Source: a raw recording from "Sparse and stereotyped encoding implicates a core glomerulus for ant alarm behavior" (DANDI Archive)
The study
The authors image odour-evoked calcium in the antennal lobe, the brain's first smell centre, of living clonal raider ants (Ooceraea biroi). They ask how alarm pheromones are represented across its glomeruli and how alike this is between individuals. Each recording gives one alarm pheromone, general odorant or paraffin oil.

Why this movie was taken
It is a negative control, paraffin oil alone, from the general odorant set; the same ant also received isopropanol and ethanol. The worker, 60 days into adulthood, carries ObirOrco-QF2 and 15xQUAS-GCaMP6s, so olfactory sensory neuron axons brighten as calcium rises. Right antennal lobe; up is lateral, right anterior, though the picture may be rotated or mirrored. Left panel: fluorescence, dim planes brightened. Right panel: rise over the first two volumes, black 0% or less to white +150%; falls are not shown, and movement or depth drift can cause speckle, patches or bright edges. Two-photon, maximum projection of 8 of 33 planes (35-140 µm deep, 15 µm apart), 0.83 volumes per second, 40 frames over 0-47.18 s, 0.385 µm pixels. Paraffin oil given 2.3-7.3 s. Sideways shifts corrected per plane; bleaching not corrected.

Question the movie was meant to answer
Does fluorescence in the lobe change during or after paraffin oil alone, and if so, where and when?

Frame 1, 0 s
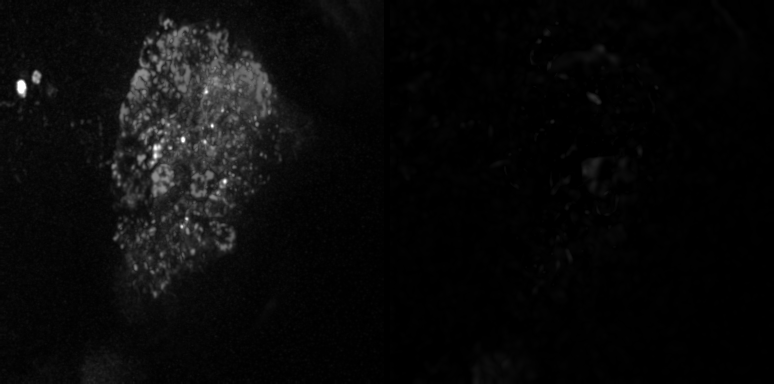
The antennal lobe is resting here, about 2 s before paraffin oil arrives. It is where olfactory sensory neurons from the antenna end in glomeruli, rounded knots of neuropil. Work in ants and other insects indicates that neurons sharing an odorant receptor generally converge on the same glomerulus; clonal raider ants have roughly 500. Odour opens receptor-Orco channels, the neuron fires, and calcium enters its axon terminals through voltage-gated channels. GCaMP6s in Orco-expressing neurons therefore reports sensory input to the lobe, not the projection neurons or local interneurons that process it.

Resting GCaMP6s fluorescence fills the lobe with packed, lumpy terminals, some forming ring-like glomerular outlines, so the axons are labelled well enough to reveal a response. The brightest puncta could be dense terminals or autofluorescent material; brightness alone does not mean activity.

The lobe shows only faint patches of change, one in its central part and one along the lateral edge. Because this volume is half of its own baseline, they mean only that it differs slightly from the next volume, through spontaneous firing or slight tissue movement. The test is whether the oil, or the airflow and mechanical disturbance of its delivery, excites any glomerulus beyond this background.

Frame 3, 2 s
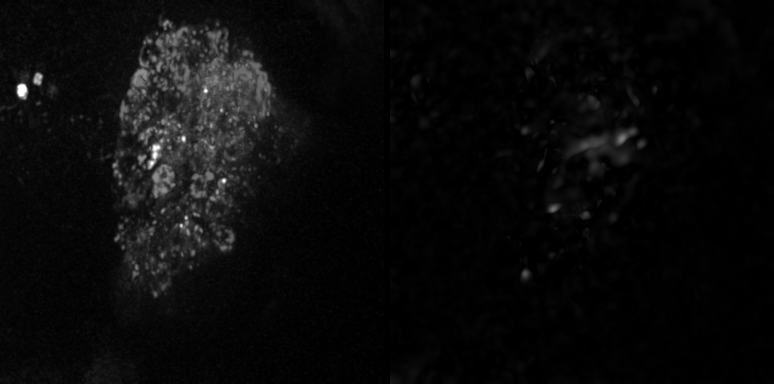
The lobe shifts slightly just as paraffin oil delivery begins, and there is no clear sensory response yet. The quiet second volume says little about firing, since the first two volumes together define the baseline. In this third one, modest rises appear together: a slanting streak across the central lobe, ending in brighter spots on its anterior side, a small posteromedial patch, and scattered puncta medially. A glomerulus driven by its receptor neurons should brighten as a compact knot, whereas the streak is elongated and blurred.

The raw fluorescence favours some movement. One central punctum fades, a cluster on the posterior side changes shape, and the bright bodies outside the lobe are also displaced. Different terminals have probably moved into the imaged planes, perhaps because the ant moved; the frames do not show why.

Real calcium entry remains possible in the streak. A purely mechanical stimulus should be small if delivery was as in a related study from this group, where a constant air stream was merely redirected through the vial and the antennae were restrained (PMC11265976). Persistence while the tissue holds still would support calcium; a quick return or further shifting would favour movement.

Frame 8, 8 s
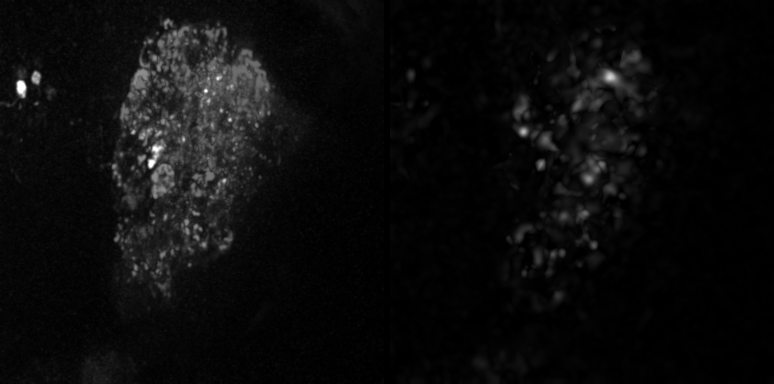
During the oil delivery, a band across the central lobe brightens and recovers while the lobe itself moves and settles. The band keeps one place and shape, strengthens to a rise of about 55% at 5 s, is faint by 6 s and gone by 7 s, while delivery is still ending. A small posteromedial patch rises and falls with it. The lobe is most displaced near 4 s, when the central punctum dims, the ring-like central glomerulus breaks up and its posterior neighbour rounds up. By 5 s that punctum is back, yet the band is still growing, so the band does not simply follow the lobe's overall position.

Receptor neurons could have fired and adapted, whether driven by the delivery or spontaneously, or one plane could have shifted alone. The band starts early for an odour: in this ant's isopropanol recording, glomeruli begin to brighten only near 5 s and stay raised for about 10 s.

At 8 s, just after delivery, mottled rises appear throughout the lobe, strongest at an anterolateral spot. The terminals change form much as they did near 4 s, so this is probably another displacement rather than an off-response, though it could hide one.

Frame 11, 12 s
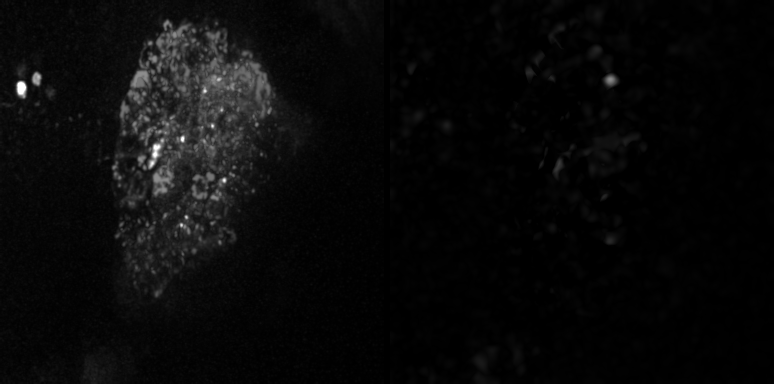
The lobe was probably displaced in depth for about 3 s and has now settled back, so the widespread rise after the oil was not a sensory off-response. The mottled pattern kept nearly the same layout through 11 s, then almost all of it vanished within one volume. At the same step the terminals changed form: a central punctum and several medial ones reappeared, and a ring-like glomerulus in the central lobe became sharper. Calcium should clear from terminals more gradually under slow GCaMP6s, and clearing would not rearrange their shapes.

One anterolateral spot differs: it strengthened by 10 s and remains, weaker, at 12 s, after its neighbours have gone. Lingering calcium in a few axon terminals could explain it. However, it sits on a bright punctum in the raw fluorescence, where a small leftover shift would also register as a rise.

The abrupt return also weakens my case for calcium in the earlier central band, since this tissue can move away and settle back.

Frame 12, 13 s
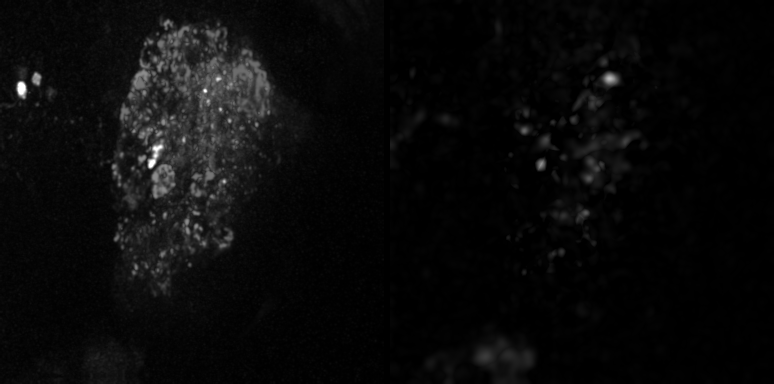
The lobe moves again about 6 s after the oil ended, so the settling I described at 12 s was brief. Within one volume the terminals change form: the central punctum disappears, the ring-like central glomerulus loses its outline, and a neighbouring glomerulus on its posterior side becomes rounder and clearer. Scattered rises return at the same step through the central and medial lobe, and a dim body outside the lobe, on its medial side, registers a rise too. Depth displacement probably explains this better than receptor neurons of many types firing together. The ant may be moving spontaneously, although the frames do not show the cause.

The anterolateral spot also strengthens and widens with this shift. That makes lingering calcium less likely there, since a decaying response should not regrow in step with displacement, but renewed firing is not excluded. A faint slanting streak crosses the central lobe, roughly where the earlier band lay, further weakening the case that the oil evoked that band.

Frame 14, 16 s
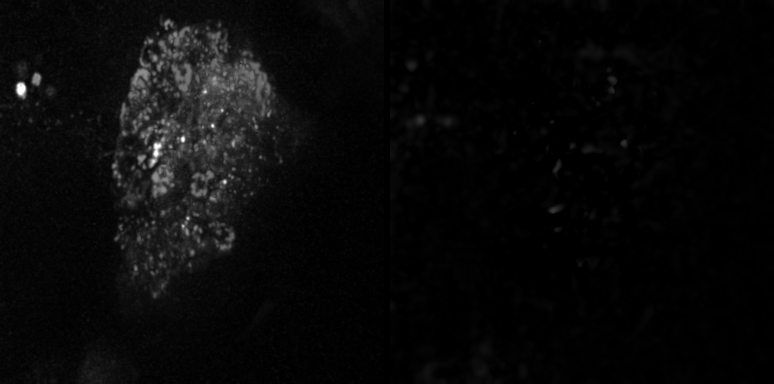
The lobe settles back towards its resting position about 9 s after the oil ended, and no sustained sensory response is left behind. It was still displaced at 15 s: the central streak had faded, but scattered rises remained and new ones appeared laterally, so the tissue was still shifting. The central punctum had already returned by then. By 16 s the ring-like central glomerulus has regained its outline, its posterior neighbour looks lobed again, and nearly all the rises have gone.

The anterolateral spot, strong at 15 s, drops with the others to a few faint dots, and its punctum dims in the raw fluorescence. Slow GCaMP6s should leave more of a tail if calcium were clearing from axon terminals, so movement of that punctum in and out of the imaged planes explains the spot better than the lingering calcium I considered at 12 s. Brief firing hidden by the movement cannot be excluded, but this excursion follows no new oil delivery.

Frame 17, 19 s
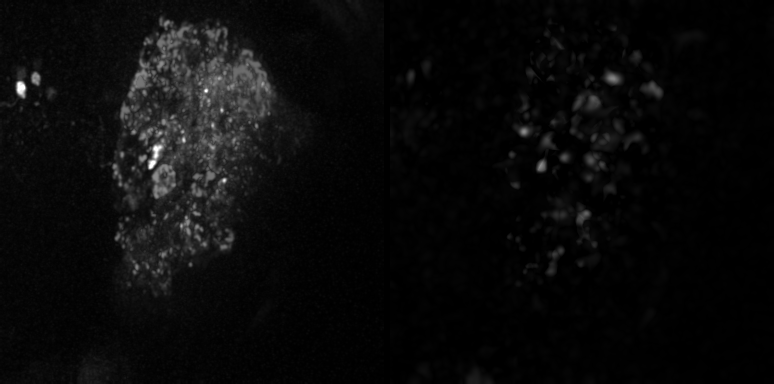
The lobe shifts again about 12 s after the oil ended, with no new stimulus, so it seems to move repeatedly on its own. The displacement builds over two volumes: scattered rises appear at 18 s while the ring-like central glomerulus keeps its outline, then spread through the lobe by 19 s as that outline breaks up, the central punctum dims and the posterior neighbour rounds up. These are the same structural changes as at 13 s. The anterolateral spot returns with them, again fitting movement better than receptor neurons firing.

Before this, at 17 s, a slanting band brightens across the central lobe, roughly where the band during the oil lay, while most terminals keep the form they had at 6 and 7 s, when the band was faint or absent. By 18 s only a faint, diffuse patch remains. A band like this therefore needs neither oil nor a displaced lobe. Brief spontaneous calcium entry into axons would fit, and so would a jolt of one plane; the loss of most of the rise within 1.2 s does not decide, since a few spikes could also fade that fast. The earlier band was more than twice as strong and lasted longer, so a contribution from the delivery is weakened, not excluded.

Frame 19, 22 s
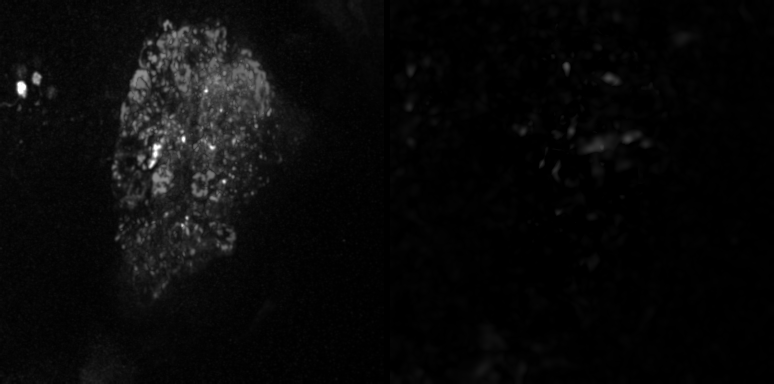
The lobe settles back towards its resting position about 15 s after the oil ended, completing another excursion without a new stimulus. At 21 s it was still displaced, though less: the scattered rises had weakened, the anterolateral spot had dimmed, and the central punctum was only starting to return. By 22 s that punctum is bright, the ring-like central glomerulus has its outline again, its posterior neighbour looks lobed, and most rises have gone. Rises vanishing as structure returns again fits depth movement better than calcium clearing from axon terminals.

As the other rises fade, a slanting band stands out across the central lobe, with separate spots at its anterior end, roughly where the bands during the oil and at 17 s lay. A faint patch was already there while the lobe was displaced. This recurrence further weakens any link to paraffin oil. Receptor neurons here may fire spontaneously, or the tissue may pass through a position that brings brighter neuropil into the imaged planes; one volume cannot separate these.

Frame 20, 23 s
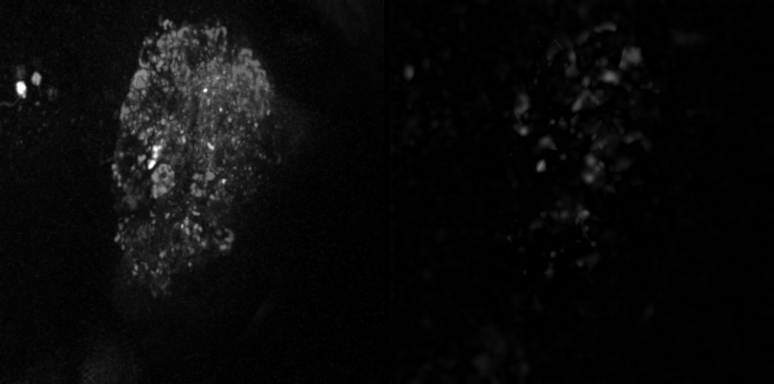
The lobe is displaced again about 16 s after the oil ended, and the excursions now look roughly rhythmic: after the displacement near 4 s during delivery, they start near 8, 13, 18 and 23 s. In one volume the central punctum dims sharply, the ring-like central glomerulus loses its outline and its posterior neighbour rounds up, as at 13 and 19 s. Rises scatter from the lateral to the medial lobe at the same step, and the edge of a bright body outside the lobe registers one too, so depth movement explains them better than receptor neurons firing. The widespread rise at 8 s fits this series, which further weakens an off-response to the oil. Internal pumping or muscle contraction might drive the rhythm, but with one volume every 1.2 s a faster movement could appear slower than it is.

The slanting central band falls to faint remnants. Because its tissue shifts at the same moment, this fall cannot show whether calcium cleared from its axon terminals or the bright neuropil left the imaged planes.

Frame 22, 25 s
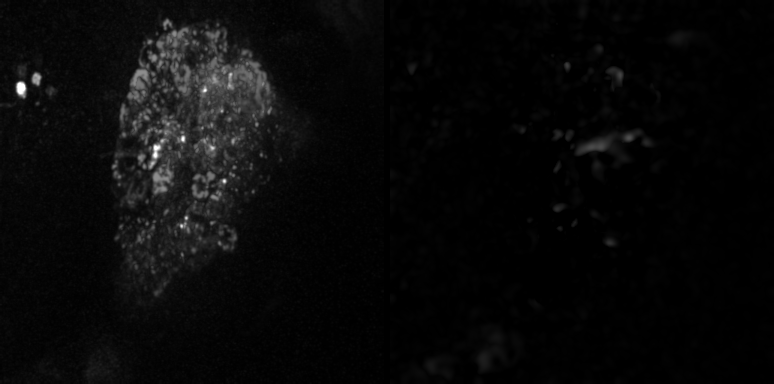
The lobe settles back again about 18 s after the oil ended, and the slanting central band returns as it does so. The displacement held through 24 s, with nearly the same layout of scattered rises. By 25 s most rises have vanished in one volume, the central punctum is bright again, the ring-like central glomerulus has regained its outline and its posterior neighbour looks lobed. The round anterolateral spot disappears with them, as expected if it follows depth rather than calcium in receptor axons. A weak crescent is left about 4 µm further anterior, where a different terminal or the edge of one may now be in view.

The band has the same slant and anterior spots as at 22 s, with only faint fragments in its place in between. The same structure is therefore involved each time, and oil is not needed. Its absence from other settled volumes, at 12 and 16 s, means resting position alone does not produce it. It could mark a brief phase of the movement, or spontaneous calcium entry into axons masked by the excursions; its elongated form suits a fibre tract or tissue edge better than one glomerulus.

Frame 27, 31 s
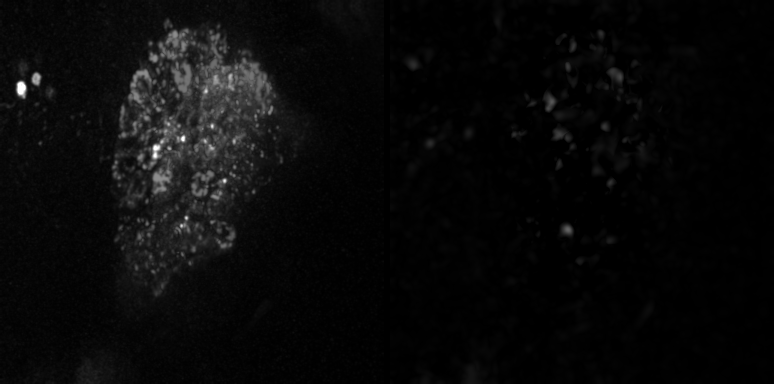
The lobe keeps shifting from about 19 to 24 s after the oil ended, but in smaller, less regular steps, with no sustained sensory response. Scattered rises return at 27 s, weaken at 28 s, partly recur at 29 s in a similar layout, then give way at 30 s to central spots resembling those at 25 s. By 31 s the terminals differ from rest in a new way: the ring-like central glomerulus looks more complete and its posterior neighbour flatter and lobed, unlike the broken ring and rounded neighbour of the earlier excursions. The lobe has probably begun to move in the opposite direction. The 5 s rhythm I proposed at 23 s looks less secure; faster movement sampled unevenly remains possible.

The anterolateral crescent strengthens and weakens with these steps but never disappears, perhaps through slow depth drift. The slanting band is gone by 27 s and does not re-form at 30 or 31 s, leaving only a faint diffuse patch.

A compact medial spot appears at 30 s and persists at 31 s. Spontaneous calcium entry could explain it, but it lies among bright puncta, where a small shift would also register.

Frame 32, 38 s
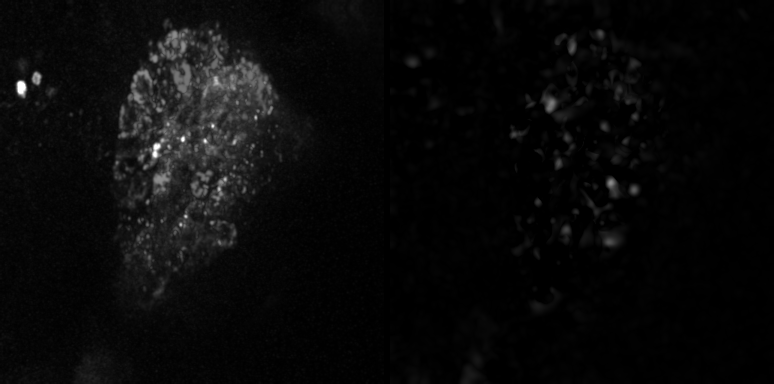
The lobe settles close to its baseline position about 26 s after the oil ended, then moves again, with no sustained sensory response. Most rises fade by 33 to 34 s, return weakly at 35 and 36 s, and spread widely at 38 s. As they spread, the posterior cluster changes from a streak to compact puncta and medial terminals lose their crisp pattern, favouring movement over receptor neurons firing together.

This displaced state differs from the early ones: the central punctum stays bright, the ring-like central glomerulus remains recognisable, its posterior neighbour shrinks instead of rounding up, and the anterolateral site does not brighten. It resembles the milder shift at 31 s, so the lobe has probably moved further in that second direction. The anterolateral crescent, present since 25 s, fades as this happens and was therefore not a lasting response.

The medial spot seen at 30 s fades by 34 s and returns weakly from 35 s, as neighbouring rises do, so shifting puncta now seem likelier than persistent calcium. The compact spots just anterior to the ring at 38 s could include spontaneous firing, but one volume during movement cannot show it.

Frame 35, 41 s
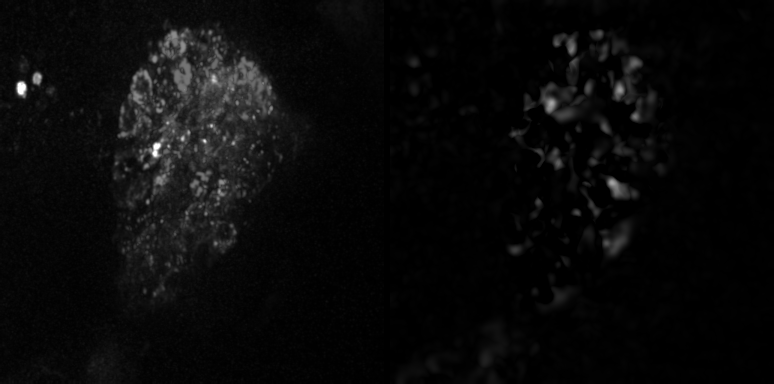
The lobe settles almost to baseline about 32 s after the oil ended, then is displaced again, more strongly by 34 s. Most rises disappear at 39 s, return at 40 s in nearly the layout of 38 s, and strengthen and spread at 41 s. As they do, the medial terminals lose their crisp puncta, the central punctum dims and a lateral glomerulus shows a clearer ring. Loss of some terminals while others come into view favours depth movement over many receptor types firing together. Faint tissue outside the lobe, on its medial side, also registers rises, even at 39 s when the lobe is nearly quiet.

The spots just anterior to the central ring vanish and return with this pattern, then merge into a broader patch, which weakens the spontaneous firing I allowed at 38 s. The growing rise probably reflects a larger displacement, not a delayed response to paraffin oil, though small calcium signals could be hidden.

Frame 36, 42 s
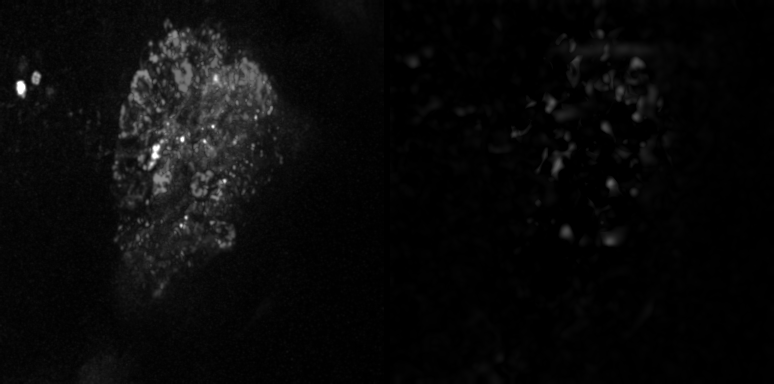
The lobe moves most of the way back towards its resting position about 35 s after the oil ended, so the growing rise at 41 s was not the start of a delayed response. In one volume the broad posterolateral patch shrinks to small remnants, the patch just anterior to the central ring contracts to a compact spot, and the faint tissue medial to the lobe goes quiet. Structure changes at the same step: the central puncta sharpen, the central ring regains its outline and the lateral glomerulus loses its clear ring. Calcium leaving axon terminals would not do this, and under GCaMP6s should leave more of a tail.

The return is incomplete. Scattered anterolateral rises persist, and a compact medial spot appears, which could be spontaneous firing or a newly exposed terminal. A faint, straight bar crosses the lateral lobe and seems to run past its edge, as tissue jerking while a plane is scanned might produce; this would support movement faster than the volume rate.

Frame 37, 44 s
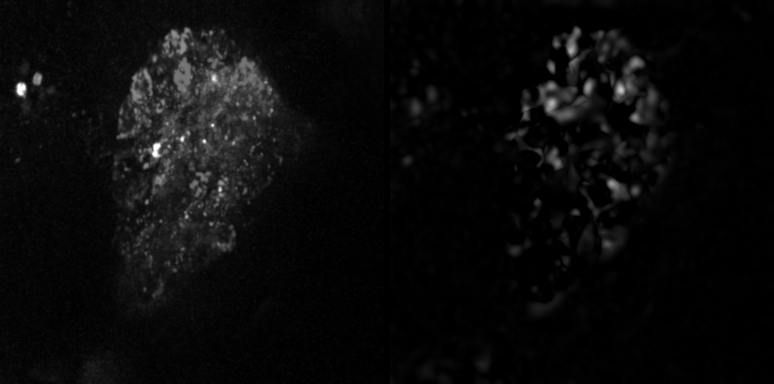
The lobe is strongly displaced again about 36 s after the oil ended, one volume after its partial return, so this is probably another excursion rather than a delayed sensory response. Broad posterolateral rises return roughly where they were at 41 s, and the patch just anterior to the central ring enlarges. The terminals change form at the same step: the central ring breaks into separate clumps, the elongated posterior cluster becomes compact, and the lateral glomeruli lose their outlines or fill in.

Some rises form thin, curved and branching lines around areas without a rise. This suggests glomerular edges shifting over dimmer gaps; receptor neurons filling a glomerulus with calcium should brighten its interior. The bright bodies posterolateral to the lobe and faint tissue medial to it also register rises.

The compact medial spot from 42 s has largely gone, favouring a briefly exposed terminal over spontaneous firing. The straight lateral bar lasted only one volume, as a brief jerk would. Calcium changes hidden beneath this movement remain possible.

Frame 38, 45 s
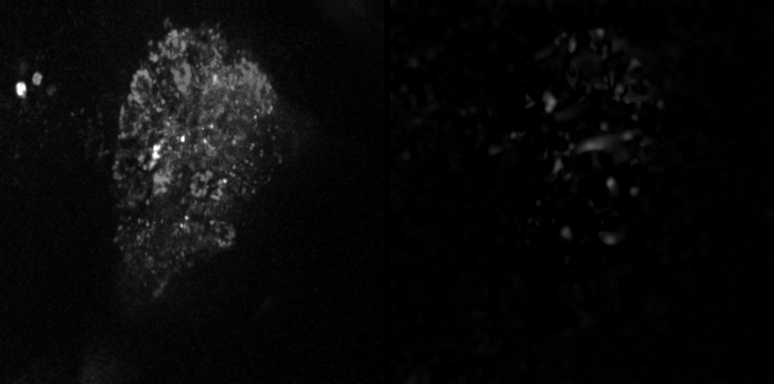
The lobe settles back again about 38 s after the oil ended, so the strong rise at 44 s was another excursion, not a delayed response to paraffin oil. In one volume the broad posterolateral patch shrinks by about half and the branching lines nearly vanish, the central ring re-forms, the posterior cluster lengthens and the lateral glomeruli regain their outlines. As before, calcium clearing from receptor axon terminals would not restore structure this way. The compact medial spot from 42 s also returns with this position, as a terminal moving in and out of view would.

The slanting central band stands out again, with a spot near its anterior end, roughly where it lay at 5, 17, 22 and 25 s; at 44 s only faint patches occupied this place. Its return so long after delivery further weakens any link to the oil. The terminals have gone back almost exactly to their arrangement at 42 s, yet the band was absent then. The overall position of the lobe therefore does not produce it, and spontaneous firing in a group of axons becomes more plausible; a brief shift confined to one plane could still look the same. The compact spots left anterior to the ring look like incomplete return.

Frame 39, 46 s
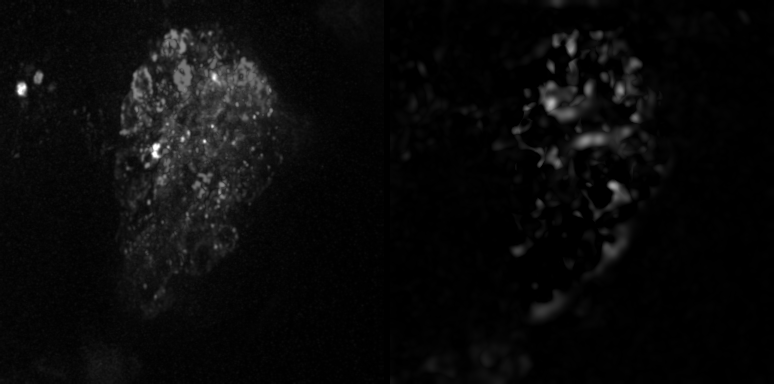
The lobe is displaced again about 39 s after the oil ended, so the settling at 45 s lasted one volume. The central ring breaks into clumps, the central punctum dims, and the medial terminals lose their bright puncta while a faint ring-like outline emerges near the anteromedial edge. Rises spread at the same step and trace curves around dark gaps and along the lobe's anteromedial border to its medial tip. Displaced glomerular edges and lobe margin would produce this more readily than receptor neurons filling glomeruli with calcium, and tissue medial to the lobe registers rises too.

The slanting central band survives this displacement, brighter and now as two joined spots centred slightly posterior to the earlier band. Outlasting so large a move makes spontaneous calcium entry in these axons harder to dismiss, but its changed shape allows that different neuropil now fills part of its place.

So far, no rise is clearly attributable to paraffin oil; movement could still hide small calcium signals.

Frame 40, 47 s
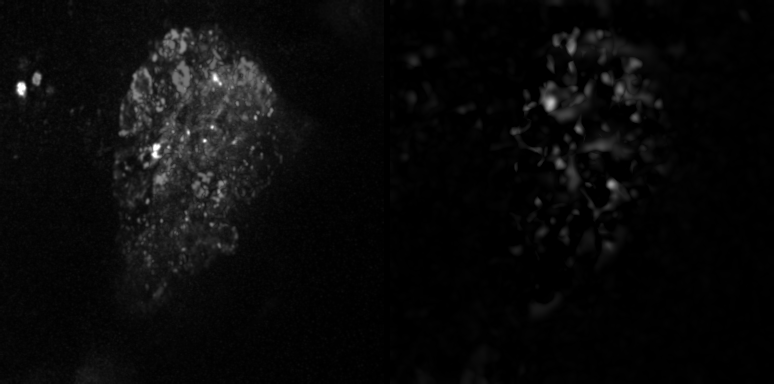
The lobe is still displaced about 40 s after the oil ended, though in a slightly different position, and the recording ends without a sensory response I can link to paraffin oil. Many scattered rises and the curved lines around the central dark gap keep their layout from 46 s, while those along the anteromedial border and medial tip nearly vanish. The medial tip and the faint anteromedial ring also become less distinct in the raw fluorescence, so changing depth explains this better than calcium leaving receptor axon terminals.

The slanting central band loses its two joined spots and dims to a diffuse patch. Calcium clearing could contribute, but a new elongated patch just posteromedial to it suggests shifting tissue.

Over the whole movie, the band and the small posteromedial patch that rose with it are the main candidates during delivery. The band recurs long afterwards without oil, but at no more than about half its strength at 5 s. Paraffin oil therefore probably drives little or no lasting receptor input detectable here, although movement could hide weak or brief responses.

